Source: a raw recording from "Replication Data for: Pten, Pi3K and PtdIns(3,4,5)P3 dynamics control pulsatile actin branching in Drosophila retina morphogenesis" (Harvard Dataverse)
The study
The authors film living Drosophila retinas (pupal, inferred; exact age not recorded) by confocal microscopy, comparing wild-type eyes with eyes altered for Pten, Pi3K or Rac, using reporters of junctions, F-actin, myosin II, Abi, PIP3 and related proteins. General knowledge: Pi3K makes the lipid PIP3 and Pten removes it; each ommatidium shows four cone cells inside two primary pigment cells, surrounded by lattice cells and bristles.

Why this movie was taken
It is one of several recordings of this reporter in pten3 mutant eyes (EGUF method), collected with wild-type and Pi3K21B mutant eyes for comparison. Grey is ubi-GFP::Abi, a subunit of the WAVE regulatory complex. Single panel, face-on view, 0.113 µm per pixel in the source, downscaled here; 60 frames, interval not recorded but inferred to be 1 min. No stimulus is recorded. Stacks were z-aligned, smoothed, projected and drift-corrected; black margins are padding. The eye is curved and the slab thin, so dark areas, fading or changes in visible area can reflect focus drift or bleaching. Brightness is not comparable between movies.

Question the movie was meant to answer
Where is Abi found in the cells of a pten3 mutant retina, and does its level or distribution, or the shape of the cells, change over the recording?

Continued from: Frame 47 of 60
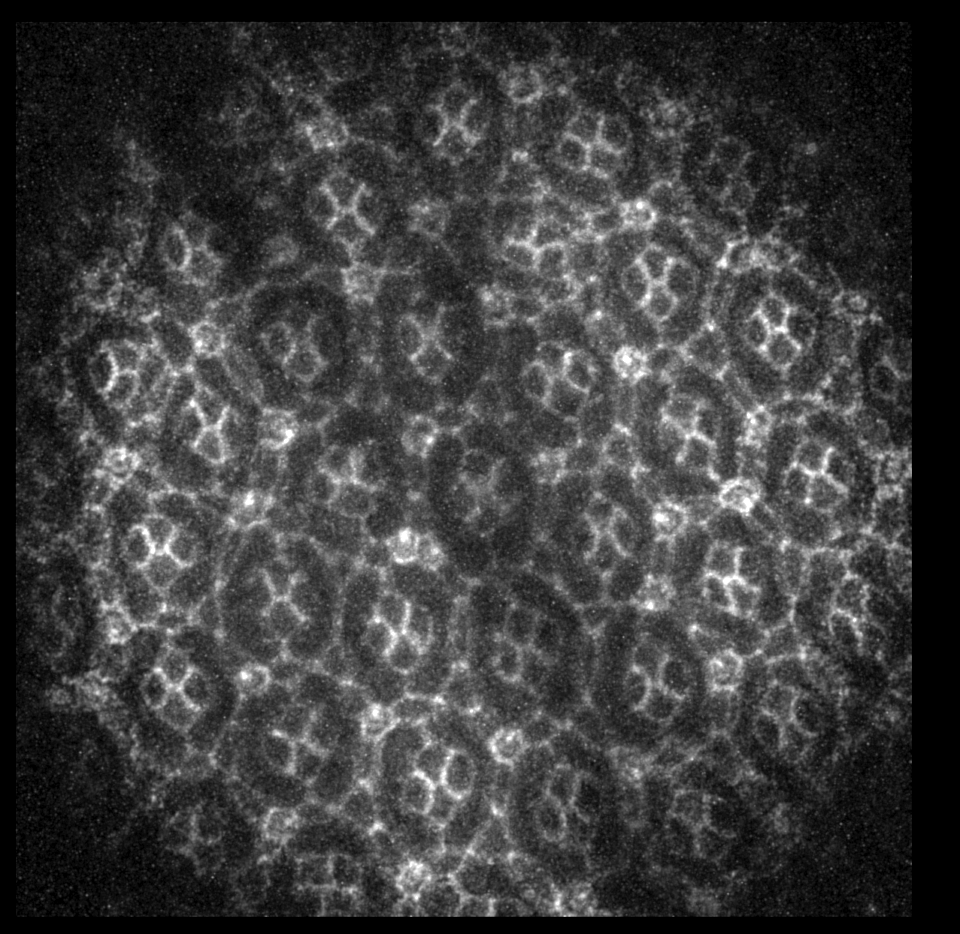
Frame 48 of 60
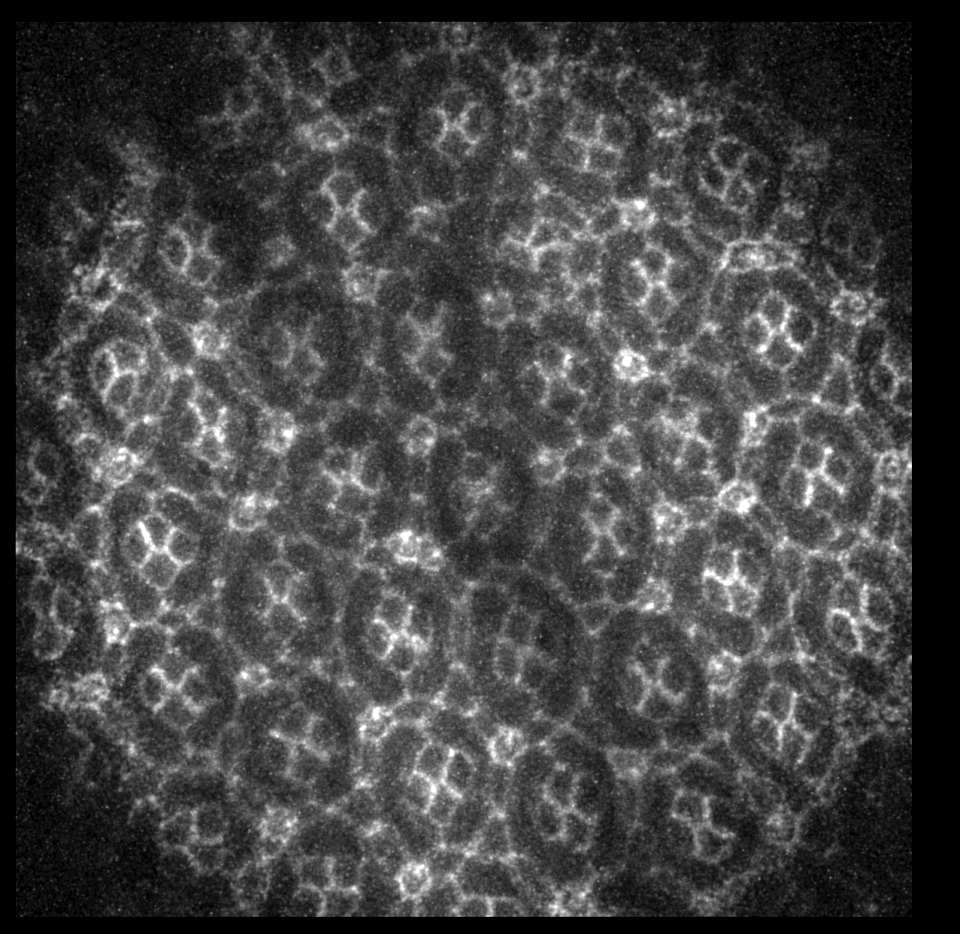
The marginal ommatidia turn out to have the same basic architecture as those nearer the centre: around much of the eye's edge, quartets that were faint or fragmentary now show cone cells sharing Abi-rich contacts, with low-Abi primary pigment cells and lattice borders around them. Cells could not assemble this in one frame on so many sides at once. As several central quartets soften meanwhile, the section has most likely moved deeper into the curved epithelium, bringing the margin's junctions into the slab. The ragged quartet at the margin beyond the Y-shaped vertex resolves into a coherent group, which supports treating its earlier distortion as a sectioning effect.

The bristle group at the outer end of the link keeps its open ring, and the Y-shaped lattice borders persist. Cone contacts still differ in Abi from arm to arm, but across this depth change brightening cannot be read as WAVE recruitment, and no neighbour exchange is resolved.

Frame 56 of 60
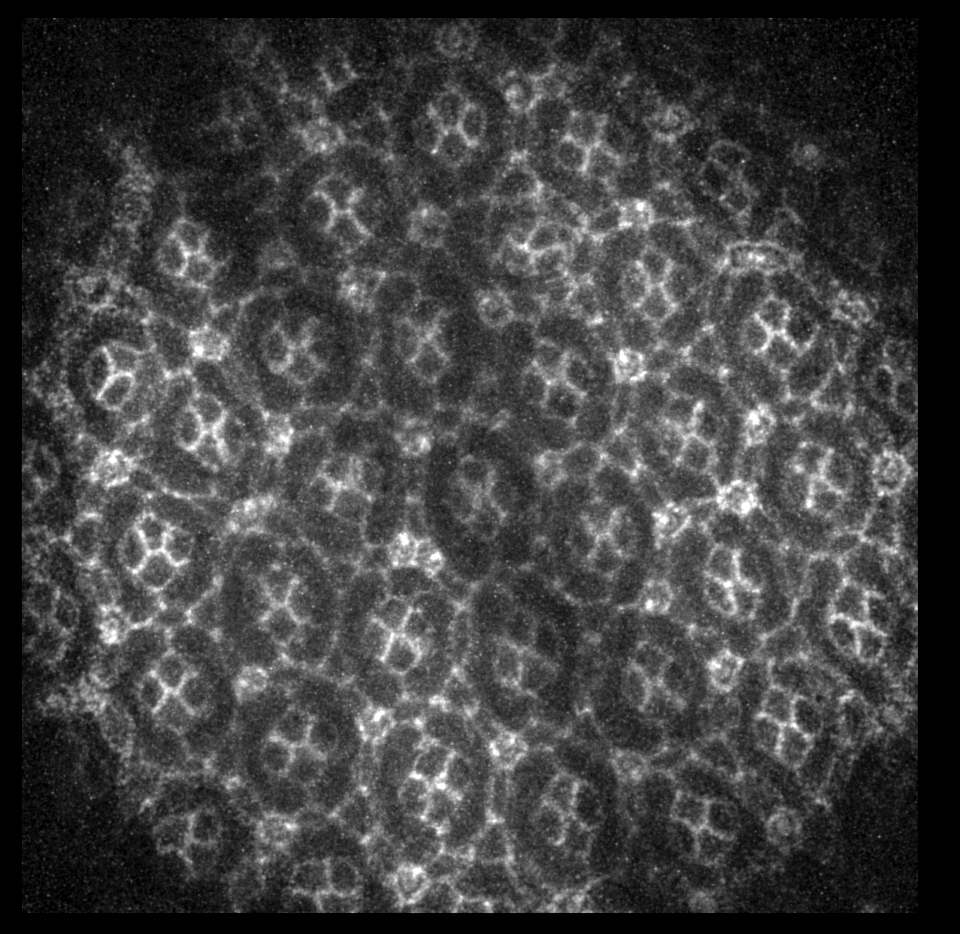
The cone cells keep their neighbours over these roughly eight minutes while Abi flickers among the contacts they share. In one quartet near the eye's edge, a single arm holds most Abi at frame 48, about a quarter above the other three, but by frame 49 the arms are even again, and they are even at frame 56 around a short central contact. This is a pulse of about a minute rather than a gradual spreading, and since it coincides with the change in section depth it could be partly optical; release of WAVE from one contact remains possible. The quartet next to it gains and loses a clear H several times, so its completeness at frame 56 is no trend, while a third, closer to the edge, keeps its lopsided, Y-shaped Abi pattern throughout. Lasting patterns therefore differ between quartets, while the swings are brief.

The lattice border between the first two quartets persists but remains beaded. At opposite margins some ommatidia fade while a few inner quartets sharpen, and overall signal slips by a few percent, so the section is probably drifting again as the reporter bleaches. I see no resolved neighbour exchange.

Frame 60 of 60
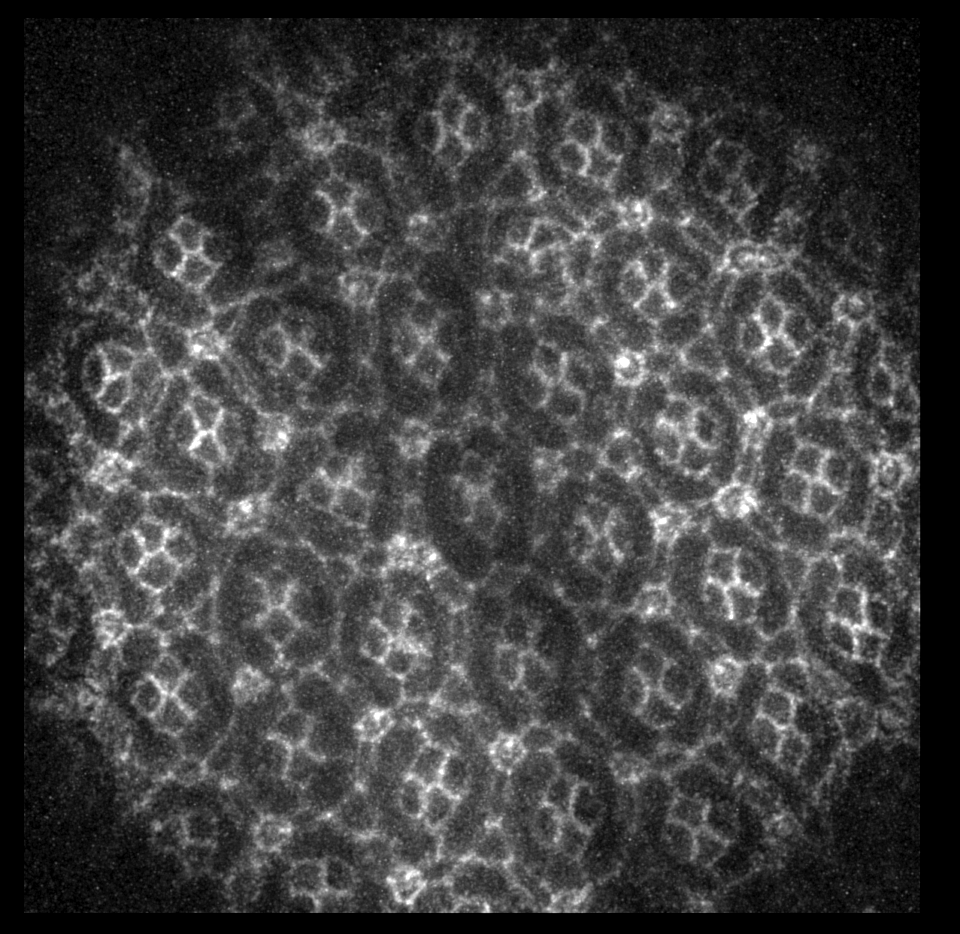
The cone cells keep shuffling Abi among shared contacts over these last four minutes or so, without a clear neighbour exchange. In the ommatidium outside the bristle-to-bristle link, Abi marks one dominant cone contact at frame 57, but from frame 58 all four cells are outlined and stay so. The quartet just inward of it keeps its single long arm ending in a fork. Lattice Abi changes too: the link goes from nearly continuous to patchy after frame 57, while paired borders leading outward from the same bristle group grow clearer. That seesaw has happened before, so WAVE release and recruitment or a small tilt in section remain equally possible.

Across the recording, this pten3 retina holds Abi at cone contacts, bristle groups and, more weakly, lattice borders. Swings at single cone contacts rarely outlast a minute or two. The slow loss of signal, greatest at the margin, fits bleaching and focus drift, and the cone groups end the same size they had at about 10 to 16 min, to within about 2% on average. Wild-type eyes carrying this reporter also hold more Abi where cone cells meet each other than where they meet pigment cells, so that preference does not depend on losing pten.

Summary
Rac-activated WAVE promotes branched actin at contacts, and in other epithelia this opposes myosin II shortening. Pten loss, by raising PIP3, would be expected to favour WAVE activity; PIP3, Rac and actin were not imaged here. Assuming 1 min per frame, this pten3 retina was followed for about 59 min. Abi stayed richest where cone cells meet one another and in bristle groups, weaker along lattice borders, and low across primary pigment cells. Individual contacts gained and lost Abi, but mostly for only a minute or two. The lattice link between two bristle groups was present from the start, peaked as one continuous line at 22 min, and was strong again at 43 min and patchy at 46 min. In one quartet a single arm dominated at 47 min and was level with the others a minute later. Neighbours held their places, and one bristle apex alternated between flattened and open. The visible area shrank as the slab drifted, recovering in steps at 27 and 47 min, and one marginal ommatidium came slowly into view while others faded, probably because the eye tilted. Many fluctuations are therefore partly optical.

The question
Partly answered. Location is clear: frames 1, 25, 36, 47 and 60 all show Abi at cone-cell contacts and bristle groups, with patchier lattice borders. Distribution fluctuates locally and briefly, with no lasting redistribution. Signal fell by about 14% at the centre and 21% at the margin in the displayed images; the steady decline and the jumps at refocusing point to bleaching and focus, so a modest true change in Abi could be hidden. Cone groups kept their size to within about 2% on average between roughly 10–16 and 52–59 min, and ommatidia kept their spacing, so no progressive shape change is seen at that scale. Individual lattice contacts were not measured well enough to exclude pulses. Two wild-type recordings show Abi in the same places, so the basic pattern is not specific to pten loss; absolute levels cannot be compared between movies.

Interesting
Cone cells carry more Abi where they touch each other than where they touch primary pigment cells: about 2.3 times in this movie and 1.9 times in two wild-type eyes, above the pigment-cell level. The preference is a confident observation; the difference between genotypes is not, because depth and age are unmatched. In fixed wild-type pupal eyes, contacts between N-cadherin-expressing cone cells have more F-actin and less myosin II than cone–pigment contacts (PMC5443664), so N-cadherin may favour WAVE there, or two membranes may simply be counted. N-cadherin knockdown and a membrane marker imaged alongside Abi would test this.

Neighbouring quartets fluctuate almost independently from minute to minute, while their slower changes are shared across the field. The slow part is probably focus. The fast part could be local WAVE control or noise: it is no larger, relative to signal, than the flicker in Abi-poor pigment-cell apices, though it persists slightly longer. My confidence that it is regulated is low. Faster, deep stacks with a junction marker, correlating Abi with contact length, would decide.

Some local patterning looks irregular throughout: a central bristle group is elongated, resolving into two adjacent rings in frame 47, and one ommatidium has small rounded cells crowding its cone group. Three other pten3 recordings also contain enlarged or irregular bristle groups and crowded lattices, whereas two wild-type eyes show compact, regularly spaced bristle groups. By eye this suggests a genotype-linked patterning defect, with moderate confidence because ages are unmatched. These could be duplicated bristle groups and incomplete pigment-cell enclosure; cell-fate markers with blind counts would test it.

